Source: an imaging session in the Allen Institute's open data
# When a grating ends, visual cortex sometimes pauses and then bursts

In this mouse, the disappearance of a striped pattern had two typical outcomes. Two times in three, activity in visual cortex eased down. On the remaining occasions it fell sharply across most of the local population, and a tenth of a second later a scattered minority of neurons fired together while the screen was still blank. The same pool of neurons supplied this burst whatever the stripes had looked like, and two cortical areas usually did it at once.

The burst peaked 0.30 s after the pattern vanished. For much of the session the next pattern was due at 0.33 s, so the burst looks like a well-timed prediction. The evidence points instead to a rebound of the network, whose likelihood depends on the stimulus and on the animal's state at that instant.

## The circuit and the experiment

Primary visual cortex (V1) receives signals from the eye by way of the thalamus and exchanges dense connections with its neighbour, the lateromedial area (LM). Both areas also receive input related to arousal and movement. The experiment asks whether such circuits learn when a stimulus should arrive.

A four-month-old male mouse stood head-fixed on a disc for 73 minutes, with no task. It moved forward faster than 2 cm/s for only 9% of the time, much of that in the opening minutes. Its neurons, excitatory and inhibitory alike, made the calcium indicator jGCaMP8s, confined to the cell body. Two-photon imaging followed 2,101 of them, 1,164 in V1 and 937 in LM, about 9.5 times a second. Each area was sampled near 65, 200, 320 and 405 µm below the surface; "deep" here means the lower two levels. Activity is given as the percentage change in fluorescence (ΔF/F), an indirect measure of firing.

Full-screen drifting gratings appeared for 0.37 s, separated by 0.33 s blanks. A six-minute mixed block showed 14 directions, with an occasional stationary or omitted grating. A 27-minute regular block then repeated one grating, which occasionally came early, came late or was left out. The mixed block was then replayed. A later irregular block showed the repeated grating after unpredictable gaps of 0.13 to 1.5 s, again with some omissions. Fast grating sequences without gaps, continuous motion, a noise movie and small patches filled the rest. The session is labelled as the fourth of a series, so gratings may already have been familiar.

## A pause comes first, and the burst follows

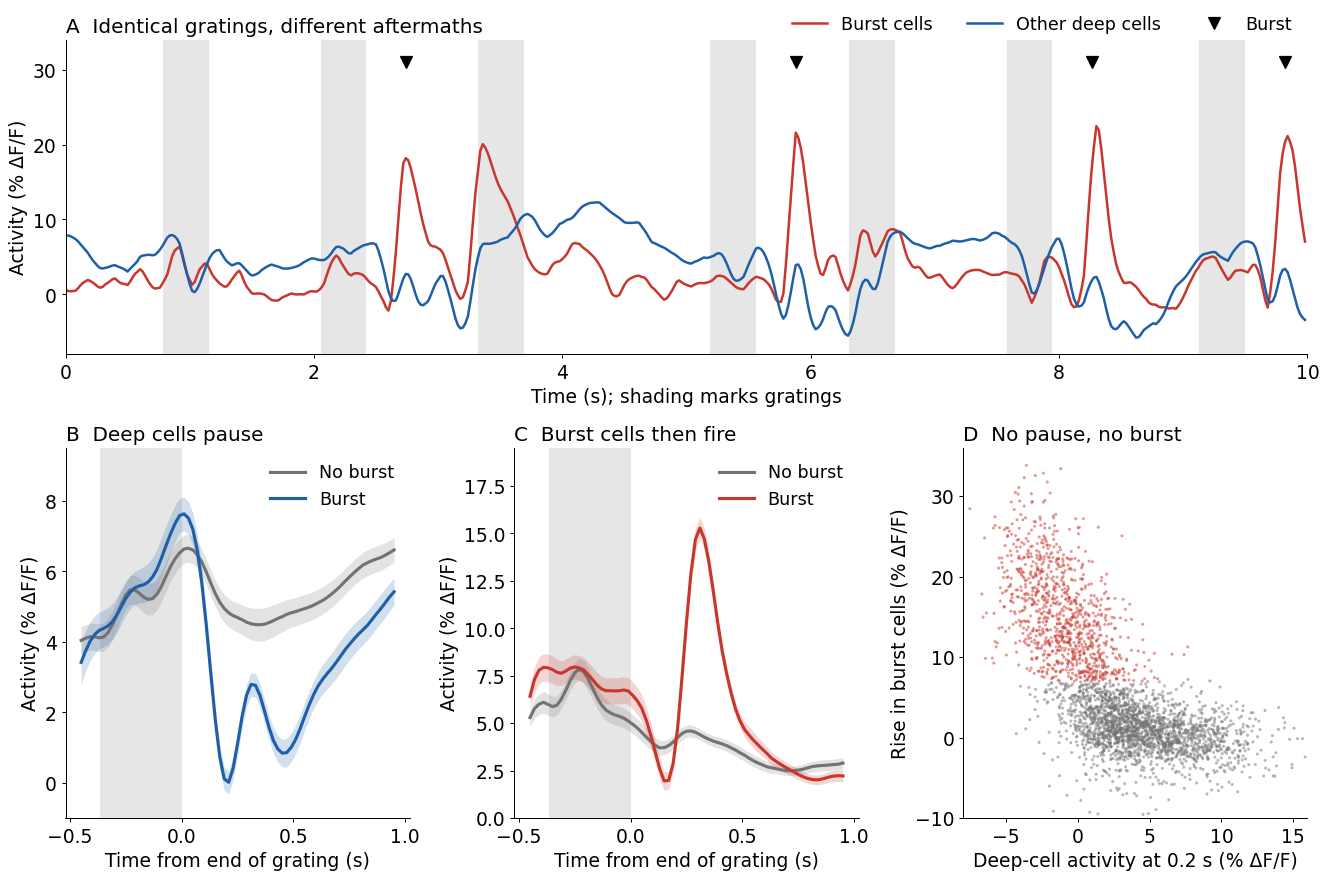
Panel A shows a clear stretch of the irregular block, in which identical gratings had quite different aftermaths. In that block 145 neurons, 7% of the population, showed a sharp peak about 0.3 s after the grating ended. None did so at randomly shifted times. I call them burst cells, meaning that they join a population burst; individual spikes were not resolved.

In the mixed and regular blocks, which played no part in choosing these cells, a burst followed 32% of 3,221 gratings. A burst here is a rise of more than 7% ΔF/F in the group's average, measured from the dip just before it. The rise averaged 15% on those trials and 1% on the others. In the mixed blocks the two outcomes formed separate clusters, while in the regular block they graded into one another. Later in a long blank, such rises appeared in fewer than 1% of sampled moments; one of these strays begins just before the third grating in panel A.

The burst grew out of a pause (panels B and C, from trials followed by a long blank). Other deep neurons began to fall about 0.1 s after the grating ended, and dropped from about 7% ΔF/F to baseline by 0.21 s. During the pause 70% of all neurons were reliably less active on burst trials than on other trials, and only a few percent were more active. The pause involved 89% of neurons at 320 µm in both areas, and 55–59% at the upper two levels.

A burst followed 89% of the deepest fifth of pauses and only 1% of the shallowest fifth (panel D). The two areas largely shared the outcome. LM burst on 73% of the trials on which V1 did, and on 11% of the rest.

Movement of the brain is an unlikely explanation, because bursts followed 40% of gratings when the disc was almost still. Background glow does not explain them either. Raw fluorescence in burst cells overshot its end-of-grating level by 6.1%, against 0.1% in the tissue around them.

Deep cells dipped a second time about 0.25 s after the first pause, but no rhythm developed: only 1% of bursts in long blanks were promptly followed by another. The event resembles a single cycle of the 3–5 Hz oscillation that mouse V1 is known to produce, both spontaneously and after visual stimuli (Einstein and colleagues, 2017; White and colleagues, 2026). Such rhythms have been tied to the loop between thalamus and cortex (Nestvogel and McCormick, 2022), although their origin is debated. My guess is that the sudden loss of visual drive sometimes lets inhibition shut this loop down, and that the burst is its restart. A shared thalamic rebound would explain why V1 and LM act together, but so would the connections between them.

## The same neurons burst after any grating

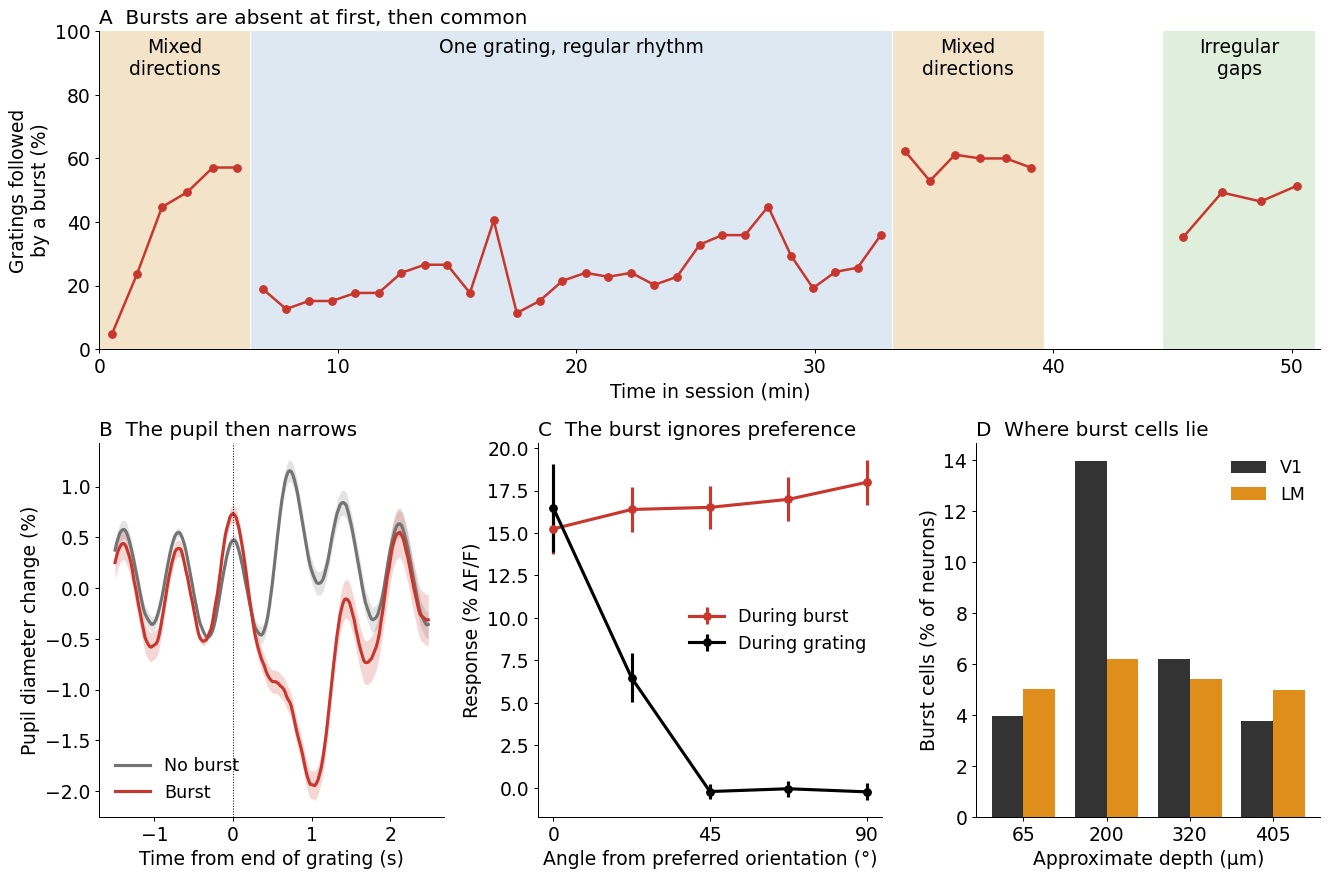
Burst cells were ordinary visual neurons while a grating was on, and 83% of them distinguished among its directions. Their average response was 16% ΔF/F at the preferred orientation and zero at right angles to it. In the burst this selectivity vanished. They rose by 15% after their preferred orientation and by 18% after the perpendicular one (panel C).

Perpendicular gratings therefore evoked unrelated patterns across these cells (correlation 0.02), but were followed by nearly the same burst pattern (0.83). The burst does not replay what was just seen. Its pattern across the whole population also lasted, correlating at 0.75 between the first block and the irregular block some 45 minutes later.

Burst cells made up 14% of V1 neurons at 200 µm and 4–6% everywhere else (panel D). They did not cluster: 9% of a burst cell's near neighbours were burst cells, as expected by chance. The group is the strong end of a continuum, since 18% of all neurons showed some overshoot when about a thousand bursts were pooled. Any one burst detectably recruited about a quarter of the 145.

Membership seems to be a property of the cell, stable within the session and separate from its visual preference. These neurons may receive especially strong input from the rebounding source, or escape inhibition earliest. Some may be interneurons, which this labelling cannot distinguish.

## Stimulus and state set the odds

Three observations argue against the burst being a forecast. It peaked at 0.29–0.31 s in the mixed, regular and irregular blocks alike. After 103 omitted gratings in the mixed and regular blocks, no burst ever announced the next one, although it was due on the beat. And when a blank interrupted the fast sequences, where gratings lasted 0.1 s less, the pause still came about 0.22 s after the last grating ended. The timing follows the end of the stimulus, although a fixed delay learned from the many 0.33 s blanks cannot be wholly excluded.

The odds changed greatly over the session (panel A above). Bursts followed only 4% of gratings in the first minute, but 54% between the third and sixth minutes. When the opening minute's sequence was replayed half an hour later, they followed 63%. Familiarity is known to promote 5 Hz oscillations in V1 (Gao and colleagues, 2021). However, the pupil was 13% wider in the first minute than in minutes three to six, so a mouse settling down could explain the rise equally well.

The drop on entering the regular block looks like habituation, but the choice of grating accounts for much of it. That direction was a weak trigger even within the mixed blocks, producing bursts on 29% of its 68 trials, against 49% for other directions and 66% for the same stripes held stationary. Over 27 minutes of repetition, bursts actually became more common, rising from 19% in the first third to 31% in the last.

The same grating produced more bursts in the irregular block (46% of trials) than in the regular one (24%), but unpredictability need not be the reason. The mouse was stiller by then and the gaps were longer. In the regular block itself, bursts followed 42% of the gratings that came after a one-second blank.

Movement usually made bursts rarer. In the regular block they followed 30% of gratings when the disc was still and 5% during brisk movement, and the second mixed block showed the same trend. In the irregular block, none of the 37 gratings whose end coincided with a flinch was followed by a burst, against 52% of the others. The exception was the first mixed block, where the mouse walked half the time and bursts stayed at 38% during brisk movement.

From trial to trial, the pupil's next move said more than its size. In the regular block the pupil narrowed by 1.3% in the second after a burst trial, and widened by 0.4% after other trials (panel B, where the ripple follows the gratings). Across the mixed and regular blocks, bursts occurred on 45% of the trials followed by the strongest narrowing and 18% of those followed by the strongest widening. Movement, which widens the pupil, explains much of this link. With the disc still, the two kinds of trial differed by only about 0.5 percentage points in the regular block, although they differed by 1.8 in the irregular one.

The pupil is known to lag activity in cortical noradrenaline and acetylcholine fibres by roughly half a second to a second (Reimer and colleagues, 2016). A narrowing just after the burst may therefore reveal a lull in arousal just as the grating ended. Such a lull could leave the network free to collapse into a pause, whereas input accompanying a movement could hold it up. The recording cannot exclude the reverse, that the cortical event influences the pupil.

## The next grating still gets through

Because the next grating usually arrived on the heels of the burst, the event might be expected to disrupt vision. It did weaken the response a little. In the regular block, other grating-driven neurons rose by 6.9% ΔF/F in the first 0.2 s after a burst, against 8.3% otherwise. This resembles the reduced responsiveness that Einstein and colleagues reported during 3–5 Hz oscillations.

The content of the response survived. In the mixed blocks, population activity about 0.2 s into a grating identified which of the 14 directions it was on 94% of held-out trials, whether or not a burst had just occurred. By the end of the grating, accuracy was 99% in both cases. Even random sets of 200 neurons showed no loss at 0.2 s, scoring 74% after a burst and 71% otherwise. An event that affects neurons regardless of their preference probably leaves intact the differences between them that carry direction.

## Deep neurons climb through long blanks

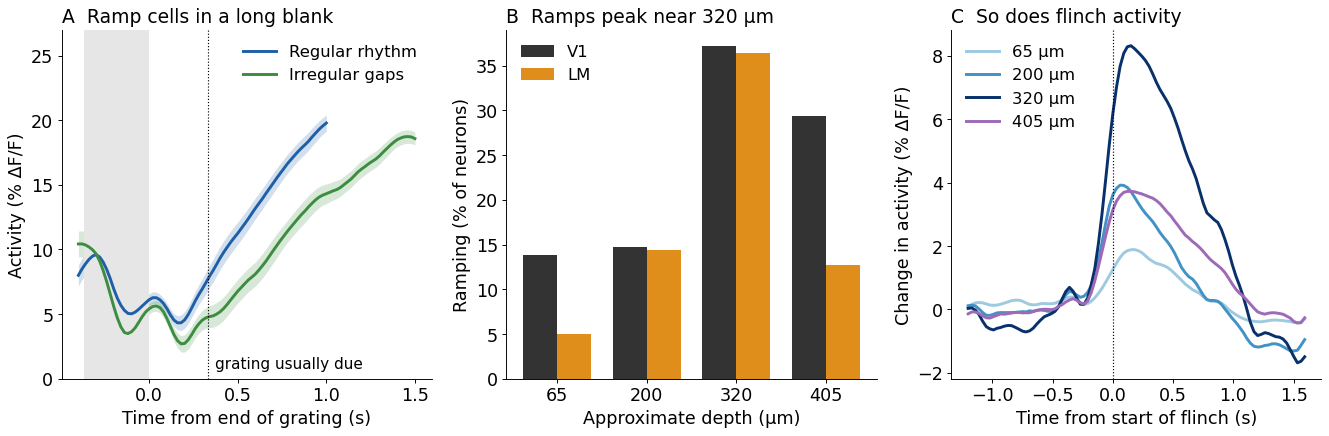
When a blank lasted a second, a slower process appeared. In the regular block 21% of neurons ramped upward, against fewer than 1% at random times. Another 13% sank, most of them cells that the grating had excited. Upward ramps were most common near 320 µm, involving 37% of V1 neurons and 36% of LM neurons, compared with 5–15% at the upper two levels (panel B). The ramp was about five times larger in cell bodies than in the surrounding tissue.

Panel A follows 243 ramp cells identified separately in the mixed blocks. They climbed from 6% ΔF/F at the end of a grating to 20% a second later. The climb began before the next grating was due and passed through that moment without a peak. It also occurred in the irregular block, where it continued through gaps of 1.5 s. Across neurons, ramp size in the two blocks correlated at 0.77.

One result favours some role for expectation. The ramp was larger under the regular rhythm, 11.5% against 8.6% ΔF/F. Yet the irregular block came later, when the pupil was smaller, and the difference nearly vanished between the last third of the regular block and the first third of the irregular one (10.3% and 9.9%). Mistimed gratings told a similar story. For gaps of 0.13 s and 0.48 s, one neuron and none, respectively, showed an effect that depended on whether the gap broke a rhythm. For one-second gaps about 50 neurons did, but only two once their activity at the end of the blank was allowed for.

The simplest mechanism is that gratings suppress the ramp cells, which recover gradually once the screen is blank. The next grating did halve their activity within 0.3 s. They would then reflect time since the last stimulus without any need to expect the next. Huang and colleagues (2026) reached that conclusion for upper-layer neurons in visual and parietal cortex. In this mouse the effect was most prevalent deeper down.

## Cortex stirs just before the mouse flinches

As the mouse grew quiet, its movements shrank to brief, stereotyped jerks of the disc. Of 95 such flinches in the last 22 minutes, during the continuous motion, movie and patches, 94% began backwards. Population activity started to rise 0.1–0.15 s before the disc moved and peaked 0.13 s after (panel C). Apart from a small blip about 0.35 s beforehand, there was no earlier build-up.

A flinch excited 32% of neurons and suppressed 2%. The average rise reached 8% ΔF/F near 320 µm but only 2% near the surface, and it was just as large when the eyes did not shift. Surface cells gave weak signals to gratings too, which exaggerates this contrast. Cells at 200 µm, however, responded to gratings as strongly as those at 320 µm and to flinches only half as much. An earlier survey found similar types of fidget response across cortical layers (Ramadan and colleagues, 2022). Although ramps and flinch responses favoured the same depth, a neuron's ramp size barely predicted its flinch response (correlation about 0.1).

Gratings could also provoke the movement. In the irregular block, 57% of 53 flinches began 0.15–0.4 s after a grating appeared, against 21% expected by chance. Locking was much weaker under the regular rhythm. Some apparently late visual activity in a resting mouse may thus be movement activity. The short lead fits a motor or arousal signal sent to visual cortex as the action starts. It does not show that these neurons initiate it, since the body may move before the disc does.

## Visual preferences stay put

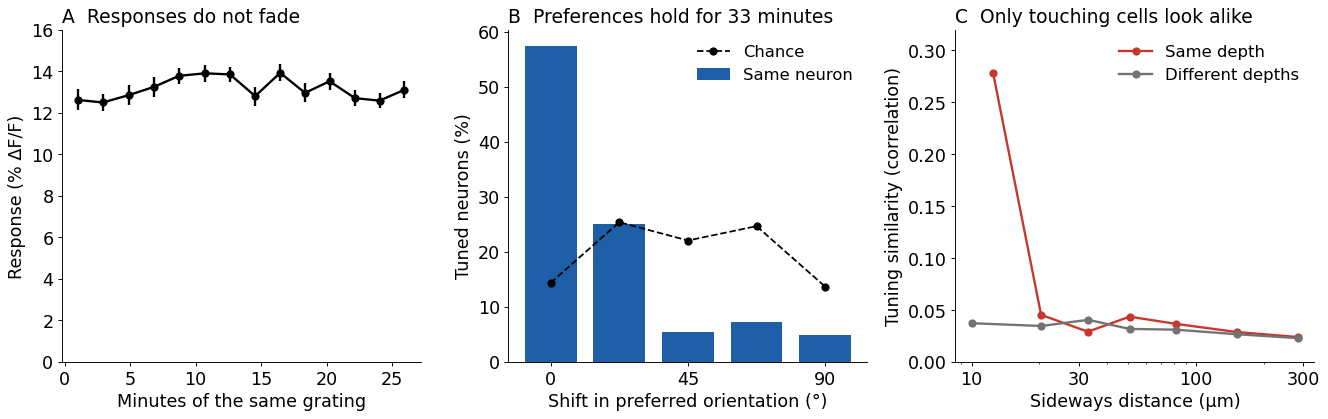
Beneath these fluctuations, the visual code was steady. More than 2,200 repeats of one grating did not wear down the 337 neurons it drove most reliably. They responded with 12.2% ΔF/F over the first 200 standard presentations and 12.9% over the last 200 (panel A). Neurons preferring that direction kept 98% of their response from the first mixed block to the second, compared with 94% for neurons preferring other directions. Any adaptation may have been completed in the opening block or on earlier days.

In the first mixed block, 77% of neurons distinguished among directions, against 2% with shuffled labels. Thirty-three minutes later, 83% of these preferred an orientation within 22.5° of their original one, where chance would give 40% (panel B). Tuning curves did change slightly, correlating at 0.82 within a block and 0.69 between blocks. The mouse walked much more in the first block, so state may account for this as well as drift.

Position said little about preference (panel C). Tuning similarity was 0.28 for cells less than 15 µm apart, but only 0.045 at 15–25 µm and 0.024 beyond 200 µm. Cells stacked above one another at different depths scored 0.04. The excess among touching cells probably comes largely from shared light. The rest fits the intermingled arrangement of preferences long known in mouse visual cortex.

## What this session adds

This is one session in one mouse, and the mechanisms proposed here were not tested by intervention. It shows that a blank screen can contain two signals that resemble anticipation: a burst close to the expected time of the next stimulus, and a ramp that grows when the stimulus is late. Both appeared without a reliable rhythm, and both look like aftermaths of the previous grating. The burst also shows what averaging conceals. A modest bump in the mean response was really a large event on a third of trials, usually shared by two areas, and largely absent on the rest.

